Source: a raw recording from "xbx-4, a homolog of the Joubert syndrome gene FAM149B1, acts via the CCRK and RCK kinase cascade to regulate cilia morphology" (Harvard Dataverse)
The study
The authors study XBX-4, the worm homolog of the Joubert syndrome protein FAM149B1, in sensory cilia. The deposit holds live movies of GFP-tagged XBX-4 in amphid, phasmid and AWA cilia, in wild type and in mutants lacking normal DYF-18 (the worm CCRK kinase), with kymographs and particle velocities.

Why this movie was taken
It is one of many recordings made for kymographs; all were deposited, including those filed as not moving or discarded, so movement should not be assumed. This one is a wild-type live head imaged at the amphid cilia. Grey is XBX-4::GFP, expressed from the xbx-4 promoter (promoter and tag order inferred from the file name); dendrites and tissue autofluorescence may also show. Single plane, one channel (488 nm), 0.133 µm per pixel, 248 frames 0.301 s apart, 0 to 74.3 s. No stimulus is recorded; age, immobilisation and body orientation are unknown. Light smoothing, fixed contrast with gamma 0.5 (brightest spots may clip), no bleach correction. The stack was probably motion-aligned, so moving black edges and whole-image jumps or rotations can be artefacts.

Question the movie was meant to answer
Where is XBX-4::GFP in wild-type amphid cilia, and does any of it move along them, in which direction and how fast?

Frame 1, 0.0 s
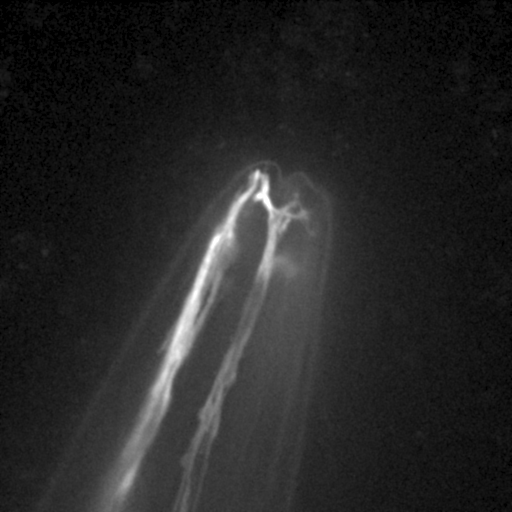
Two bundles of ciliated sensory neurons, most likely those of the amphids, the worm's main chemosensory organs, are seen at the nose of a living wild-type animal. In each amphid, sensory neurons send dendrites forward to the nose, where most end in rod-like cilia that enter a glia-lined channel open to the outside; the wing neurons, including AWA, have more elaborate endings. From other work, kinesin-II and OSM-3 carry intraflagellar transport (IFT) trains toward ciliary tips and dynein-2 returns them, while kinases including DYF-18 help control ciliary length and IFT (PMC9391949). The recording asks whether XBX-4 travels with such trains, moves otherwise or stays put.

XBX-4::GFP already fills both neuron bundles, from the dendrites up to the converging tips at the nose, so it is not confined to cilia. The smooth signal suggests a substantial diffuse pool, although overlapping neurites could hide small particles. The bright stretches nearest the nose probably contain the cilia. The brighter bundle narrows abruptly about 10 µm behind the tips, a plausible site for ciliary bases, since related sensory cilia are about 8 µm long (PMC11043347), but no base marker confirms this. The branched endings beside the other bundle may be wing or other sensory cilia. One bundle is brighter, possibly because it lies closer to focus. A single frame cannot show transport, so direction and speed remain open.

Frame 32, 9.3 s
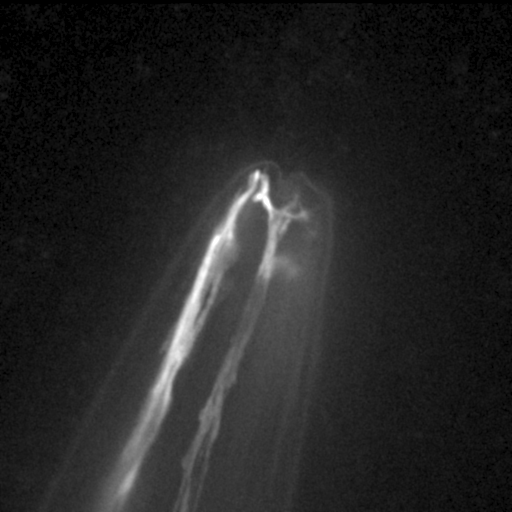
XBX-4 keeps essentially the same distribution over these nine seconds: both bundles stay filled from dendrite to nose, the bright convergence at the tips persists, and the branched endings keep their shape. A stable pattern does not mean the protein is immobile, because diffusion, or transport balanced in both directions, would leave the average signal unchanged.

At about 7.2 s the head probably shifts slightly in depth: within a frame or two the brighter bundle's dendrites gain about 8% while the fainter bundle's lose about as much, and the lateral arm of the branched endings brightens. Opposite changes this fast fit a focus shift, not bleaching or XBX-4 moving between neurons. They also make the fainter bundle's step up to its brighter distal segment stand out more. That step lies about 14 µm behind the nose and stays there, too far back to be the base of a typical rod-like amphid cilium of about 8 µm; its cause is not visible.

No particle can be followed along a cilium here. In other work, IFT trains in these cilia move at roughly 0.5 to 1.3 µm/s, so one could cross a cilium of several micrometres within this interval, and overlapping cilia and a bright diffuse pool could hide it. Transport is neither shown nor excluded.

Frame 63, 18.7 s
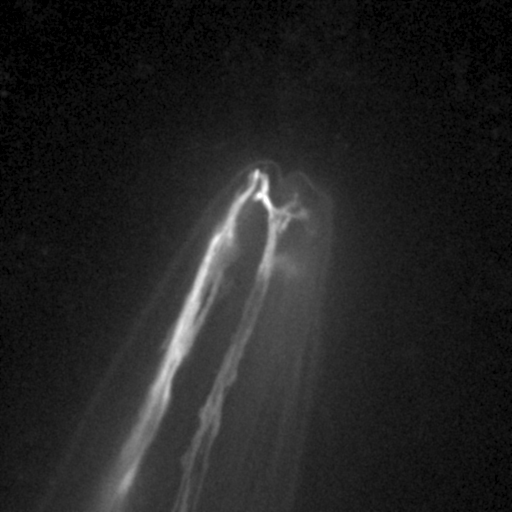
XBX-4 again keeps a steady distribution, with both bundles filled from dendrite to nose and the branched endings holding their layout. Along the fainter bundle, the small dendritic swellings stay at the same places throughout, so they are probably varicosities or crossings of neighbouring dendrites filled with XBX-4, not cargo travelling to the cilia. The step up to the brighter distal segment also stays fixed, about 14 µm behind the nose.

Just behind that step, the dendrites of the fainter bundle now separate into fine strands, while the hazy patch beside it and the brighter bundle fade by roughly 15%. A slight focus change on top of bleaching would explain this without redistribution of XBX-4, as no region gains signal to match the loss.

A small part of the XBX-4 may be travelling here. Between about 12 and 16 s, in the last 9 µm of the brighter bundle, where cilia are expected, a few very faint parallel streaks drift toward the nose over about 3 µm at roughly 0.8 to 0.9 µm/s. That direction and speed would suit outward IFT, but the streaks differ from their surroundings by only a few per cent and the dendrites sometimes show a direction bias nearly as large, so this is a hint rather than demonstrated transport. No return movement stands out.

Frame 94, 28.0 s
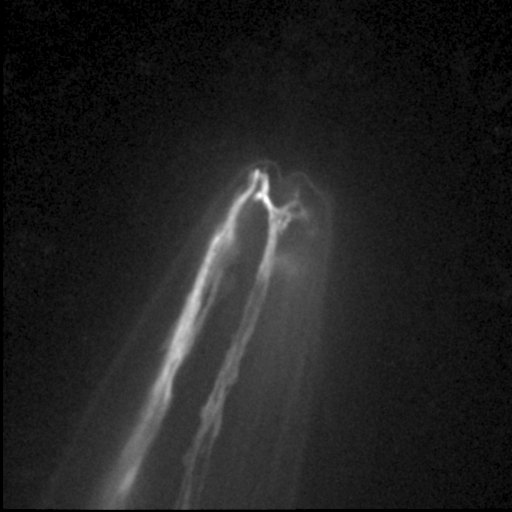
XBX-4 stays in its steady distribution, with no net shift between dendrites and cilia visible over these nine seconds. The swellings along the fainter bundle have kept their places relative to the nose. Cargo moving at even 0.5 µm/s would have travelled more than 4 µm, so this strengthens the reading that they are fixed features of the dendrites, and the step into the brighter distal segment keeps its position.

The branched endings keep their overall layout, but their outer twigs look different: the lateral arm loses about a fifth of its signal while the neighbouring straight arm brightens slightly. A slight tilt or focus change of the living head probably explains this better than remodelling of the ciliary membrane. The brighter bundle fades by about 17%, yet the middle dendrites of the fainter bundle hold or gain a few per cent. Bleaching alone should dim both, so the two bundles are probably moving in opposite directions relative to the focal plane.

No particle can be followed clearly in either direction. Most visible XBX-4 therefore behaves as a stable or freely exchanging pool, and a small IFT-borne fraction remains possible.

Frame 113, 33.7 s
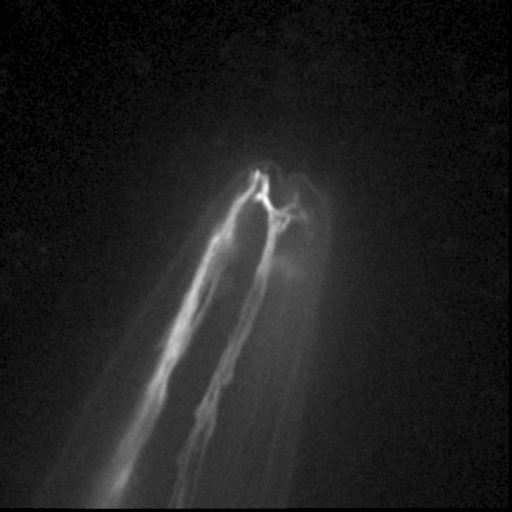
XBX-4 keeps its steady distribution through these six seconds, filling both amphid bundles from dendrite to nose with no visible net transfer between dendrites and cilia. Both bundles and the faint body outline swing back and forth together about the nose, so this is movement of the head or an alignment artefact rather than dendrites bending or cargo travelling. Relative to their own bundle, the swellings and the step into the brighter distal segment stay put.

The small loop among the branched endings is less distinct again, while the main branches persist. This supports the earlier reading that a slight tilt or focus change, rather than remodelling of the ciliary membrane, alters the outer twigs.

No XBX-4 particle can be followed toward the tips or back. The visible pool is therefore stable in its average distribution, though its molecules may still exchange by diffusion, and a dim IFT-borne fraction could remain hidden among the overlapping cilia.

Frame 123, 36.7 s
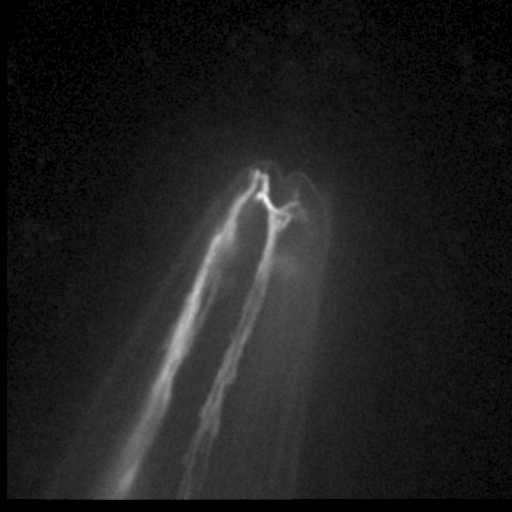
XBX-4 still fills both bundles from dendrite to nose, but the head probably tilts or shifts in depth during these three seconds. The tips at the nose and the brighter bundle's dendrites each lose about 15% of their signal, while the fainter bundle's middle dendrites gain about 10 to 20% and one straight arm of the branched endings sharpens. Dimming and brightening begin together in separate neurons, so they cannot be XBX-4 passing from one to another, and bleaching cannot brighten anything.

The bundles and faint body outline turn by about a degree together about the nose, so the head moved or the alignment rotated the image. The dendrites did not bend independently, and their swellings keep their order and spacing. The side strand beside the brighter bundle and the lateral and upright outer twigs become less distinct, fitting the same change of focus.

At typical IFT speeds a train would have covered about 1.5 to 4 µm, yet no particle can be followed reliably in either direction. Changes of focus this large could mask or mimic one, so transported XBX-4 may be absent, too dim or too crowded to separate from the larger pool here.

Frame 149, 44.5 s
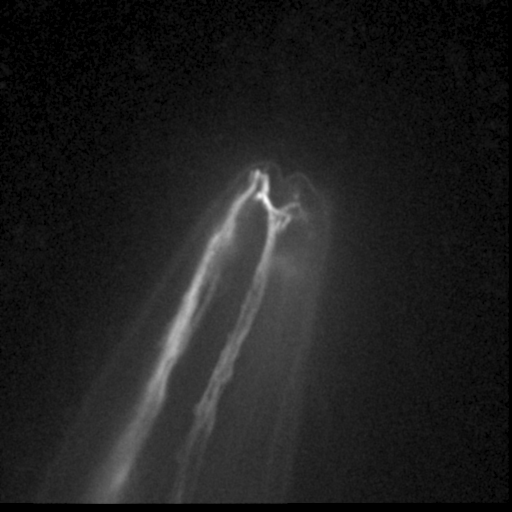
XBX-4 holds the same average distribution for another eight seconds, filling both bundles from dendrite to nose without visible net transfer between dendrites and cilia. The bundles and body outline swing together about the nose by a degree or two, so the head moved or the alignment rotated the image. In both bundles, the swellings and strand crossings keep their order and spacing from the nose, fitting fixed dendrite anatomy rather than travelling cargo.

The tips at the nose brighten by roughly 15% until about 41 s and then fade again, and the brighter bundle's dendrites follow with a smaller rise and fall. The head therefore partly swings back into focus and out again, with bleaching beneath it; XBX-4 is not being loaded into the cilia. The side strand remains resolvable and the main arms of the branched endings persist.

No particle can be followed reliably in either direction. Transported XBX-4 may be absent, or too faint to separate from the pool while focus keeps changing.

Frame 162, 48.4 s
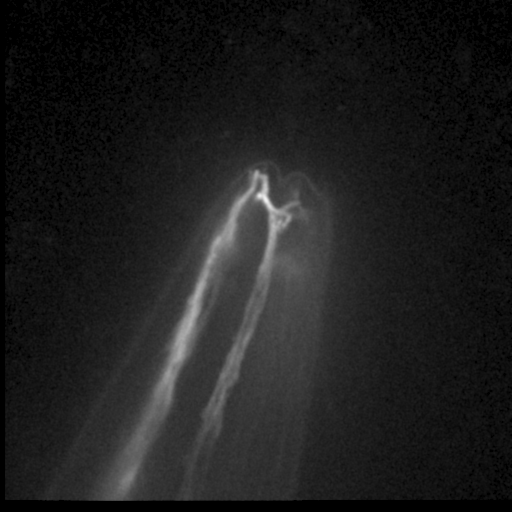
XBX-4 keeps its steady distribution for another four seconds, filling dendrites and distal endings in both amphids with no visible net transfer between them. Both bundles and the body outline swing a few degrees about the nose, partly back and forth, so the head moved or the alignment rotated the image. The paired strands and swellings of the fainter bundle swing with it but keep their order and distance from the nose, as fixed dendrite anatomy would.

At the base of the branched endings, the short prongs again outline a small loop, while the upright outer twig and the brighter bundle's side strand become fainter. A loop that comes and goes while the main arms persist fits tilt or focus better than ciliary membrane remodelling.

No XBX-4 particle can be followed toward the tips or back, even over sub-second steps. This makes bright, long-lived trains less likely, but dim or crowded ones remain possible.

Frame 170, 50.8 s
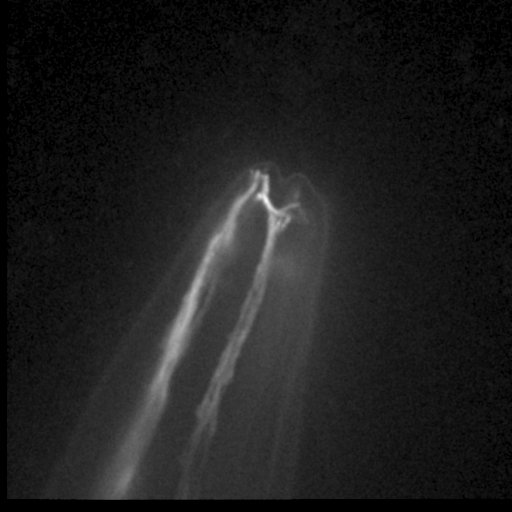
XBX-4 keeps its steady distribution over these two and a half seconds, filling dendrites and distal endings in both bundles with no net transfer between them. Both bundles and the body outline swing by about two degrees about the nose, nearly half of it in the last 0.3 s, and the swellings and paired strands of the fainter bundle keep their order and spacing, again as fixed dendrite anatomy would.

The side strand beside the brighter bundle becomes slightly clearer again, as do faint lengthwise streaks near the opposite body edge, while the branched endings keep their arms and short prongs. The strand's partial return argues that its earlier fading was a focus or tilt effect, not loss of XBX-4 from that process. The streaks could be dim neurites or autofluorescent tissue; this channel cannot tell them apart.

A train at typical IFT speeds would have moved about 1 to 3 µm, but no XBX-4 particle can be followed in either direction, so transport remains unresolved.

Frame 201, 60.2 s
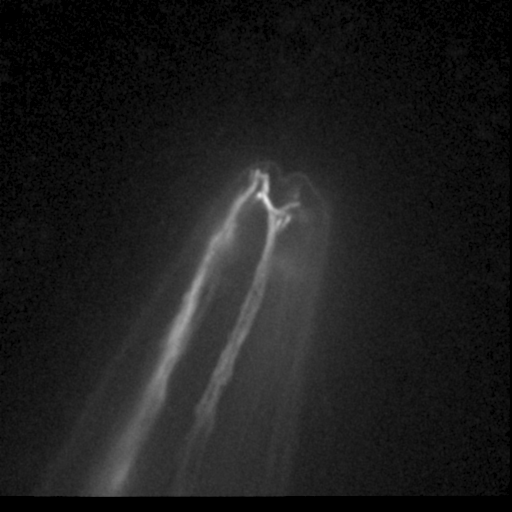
XBX-4 keeps its steady distribution over these nine seconds, filling the dendrites and distal endings of both amphids with no visible net transfer between them. The dendrites farthest behind the nose lose definition: the paired strands of the fainter bundle blur and dim, and so does the side strand beside the brighter bundle. The convergence at the nose and the main branched endings stay sharp, so the posterior dendrites probably tilted slightly out of focus, with bleaching adding to the loss. XBX-4 moving forward into the cilia is less likely because the endings do not brighten, although clipping of the brightest spots could mask a small gain.

The fainter bundle's swellings keep their order and distance from the nose through a slight swing of the whole head or image, again as fixed dendrite anatomy would. No XBX-4 particle can be followed toward the tips or back, so the visible pool looks stable on average while transport of a minor fraction stays unresolved.

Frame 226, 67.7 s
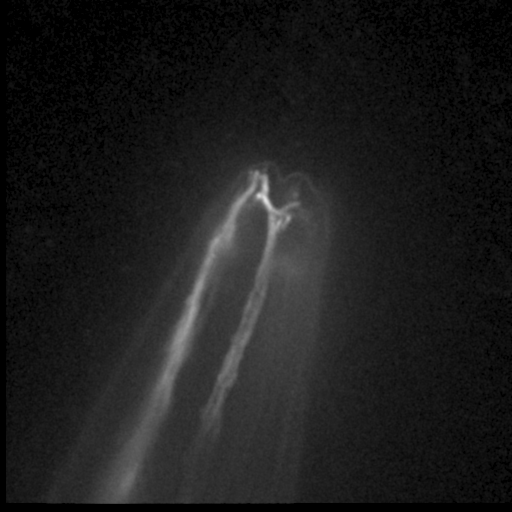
XBX-4 keeps its steady distribution over these seven and a half seconds, still filling the dendrites and distal endings of both bundles with no visible net transfer between them. Both bundles swing by about two degrees about the nose with the body outline, while the swellings and paired strands of the fainter bundle keep their order and approximate distance from the tips.

Behind its last swelling, the fainter bundle loses more definition, and the brighter bundle dims slightly, while the tips and main branches stay sharp. This again fits tilt or focus plus bleaching. The fainter bundle's step, about 14 µm behind the nose, has now almost flattened out, together with the hazy patch beside it, although the strands run through that place unbroken. The extra brightness there may come from dendrite endings or other processes lying above or below the strands, which the tilt has carried farther out of focus.

A faint spot sharpens at the outer twig without travelling. No XBX-4 particle can be followed in either direction, leaving transport unresolved.

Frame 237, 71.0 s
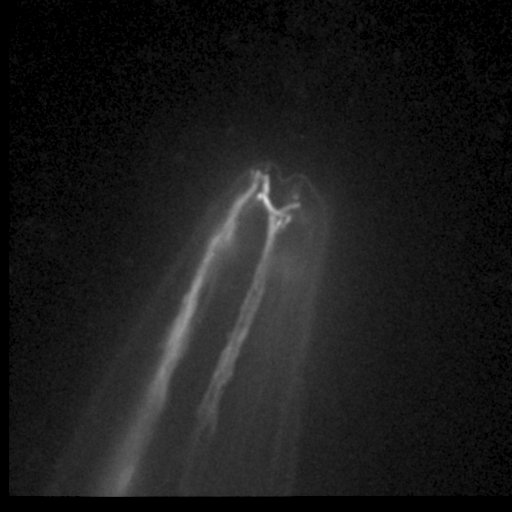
XBX-4 keeps its steady distribution over these three seconds, filling the dendrites and distal endings of both amphids with no visible net transfer between them. Both bundles swing by only a degree or two about the nose together with the body outline, so this is head movement or image alignment. The fainter bundle's strands, crossings and swellings swing with it and keep their order and spacing, as fixed dendrite anatomy would.

The faint lengthwise streaks near the opposite body edge become slightly clearer while the tips and main branched endings hold their shape, which fits a small tilt or focus change rather than new XBX-4 arriving in those processes.

A train at typical IFT speeds would have covered roughly 1.5 to 4 µm, but no XBX-4 particle can be followed toward the tips or back. Most of the visible protein still looks like a stable or freely exchanging pool, and transport of a minor fraction stays unresolved.

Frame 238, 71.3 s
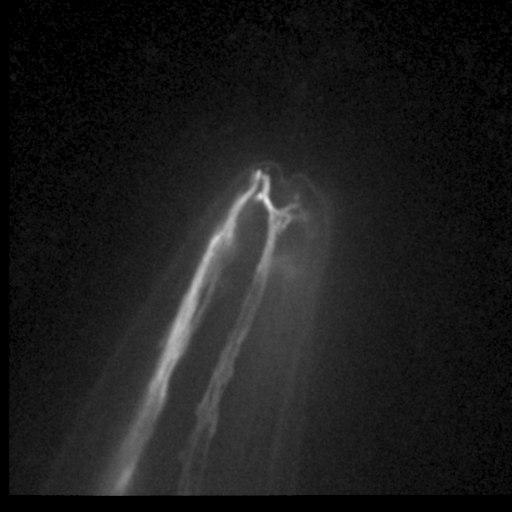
The head probably tilts or shifts abruptly in depth, bringing different parts of the same neurons into focus within a single 0.3 s step. The brighter bundle's dendrites gain about half again in signal and their side strand returns, and the fainter bundle's posterior dendrites reappear as two strands behind the last swelling, while its middle dendrites dim by about 15%. At the same moment, the straight long arm of the branched endings dims and the lateral outer arm beside it doubles in brightness. A small twitch of an incompletely immobilised worm could do this, though its source is not visible.

XBX-4 is very unlikely to have refilled these dendrites: at 0.5 to 1.3 µm/s, transport covers only about 0.15 to 0.4 µm in this time, and diffusion could reach a few micrometres at most, whereas the recovered stretches are many micrometres long. Bleaching cannot reverse like this either, so focus must explain much of the dimming these dendrites showed before. Such jumps also disturb any kymograph, and no XBX-4 particle can be followed here.

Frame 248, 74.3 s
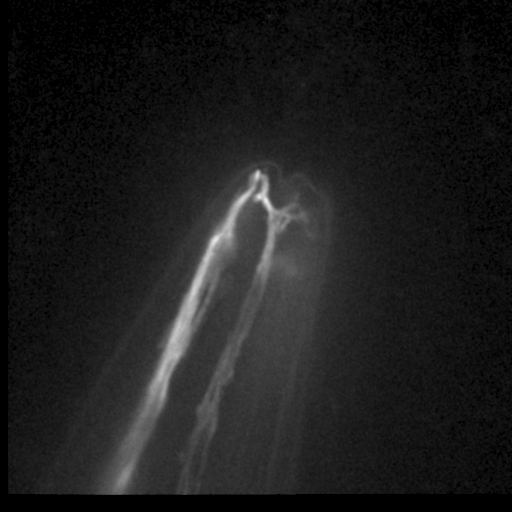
XBX-4 ends the recording much as it began, filling the dendrites and distal endings of both bundles, with no visible net transfer between them. The refocused view from the last jump completes itself within about 0.6 s and then holds: the brighter bundle's side strand separates cleanly from its neighbours, and the fainter bundle keeps its two posterior strands and its swellings in order, with its step again sharp about 14 µm behind the nose.

Among the branched endings, the lateral outer arm and a thin descending twig return and stay, while the straight long arm remains dimmer than before the jump. Ciliary membrane would be unlikely to grow in one place and withdraw in another that fast, along paths already occupied earlier, so the two arms probably lie at different depths and the shift of the head exchanged one for the other.

No XBX-4 particle can be followed toward the tips or back in these three seconds. The movie supports a broad, stable or freely exchanging pool in dendrites and probably cilia; a minor IFT-borne fraction remains possible, and only the faint tip-directed streaks in the brighter bundle between about 12 and 16 s hint at one.

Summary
Ciliated sensory neurons send dendrites to the nose, where their cilia detect chemicals. From other work, IFT motors build and maintain these cilia, and kinases including DYF-18 influence their length and IFT (PMC9391949). In this animal, XBX-4::GFP filled two sensory bundles and a set of branched endings at 0.0 s and kept essentially that distribution to 74.3 s. Dendritic swellings and crossings held their order and spacing throughout, so they behaved as anatomy, not cargo.

The visible changes were mostly optical. After small focus shifts at about 7 s and 34 to 41 s, and through a slow drift to 71.0 s, the brighter bundle lost about 60% of its dendritic signal while the middle dendrites of the fainter bundle barely dimmed. At 71.3 s the view changed within one frame, in opposite directions in the two bundles, probably through a head twitch, and by 74.3 s the layout closely matched 0.0 s. Slow tilt followed by recoil explains this better than ciliary remodelling. With focus restored, most regions remained dimmer by a similar fraction, about 35 to 40%, which is probably bleaching.

The notes called the bundles the two amphids; no marker confirms that.

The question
The movie answers the question partly. It shows where XBX-4::GFP is: in dendrites through to distal endings at the nose, probably including rod-like and branched cilia, as at 0.0, 28.0 and 74.3 s. Without a ciliary base or axoneme marker, it cannot show where dendrite ends and cilium begins, or whether XBX-4 is enriched in cilia.

The movement question stays open, with one hint. Position plotted against time along the motion-corrected bundles shows a few very faint streaks in the last 9 µm of the brighter bundle, between about 12 and 16 s, moving toward the nose at roughly 0.8 to 0.9 µm/s over about 3 µm. This fits outward IFT, but their contrast is only a few per cent and the dendrites sometimes show a bias nearly as large, so neither the direction nor the speed is established. No return movement was convincing. A steady run of simulated particles adding about 6% to the local signal stood out clearly in the same analysis, so frequent bright trains are unlikely; dim or rare ones could be hidden by overlapping cilia, a diffuse pool and changing focus.

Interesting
1. XBX-4 is abundant in dendrites as well as at the nose, and two other wild-type recordings look the same in this respect. It may be a largely soluble protein that only partly enters cilia, or the transgene may be overexpressed. The distribution is clear; its cause is not. An endogenous GFP knock-in with a transition-zone marker, plus FRAP in cilium and dendrite, would separate these.

2. Both bundles appear to converge at the same lip, although the left and right amphids open on opposite sides of the head. This could be an oblique view, or one bundle could include other head sensory neurons. The brighter bundle narrows about 10 µm behind the tips, as rod-like cilia of about 8 µm would predict, whereas the fainter bundle steps down about 14 µm behind. Confidence in their identities is low from one plane. Z-stacks with dye filling and cell-specific markers would identify them.

3. A short, bright side knob just behind the nose on the fainter bundle persists from 0.0 to 74.3 s. It could be a local XBX-4 store, a short ciliary branch or overlapping endings. Its persistence is fairly certain, its identity is not. Single-neuron expression with membrane and basal-body markers, then local FRAP, would test this.

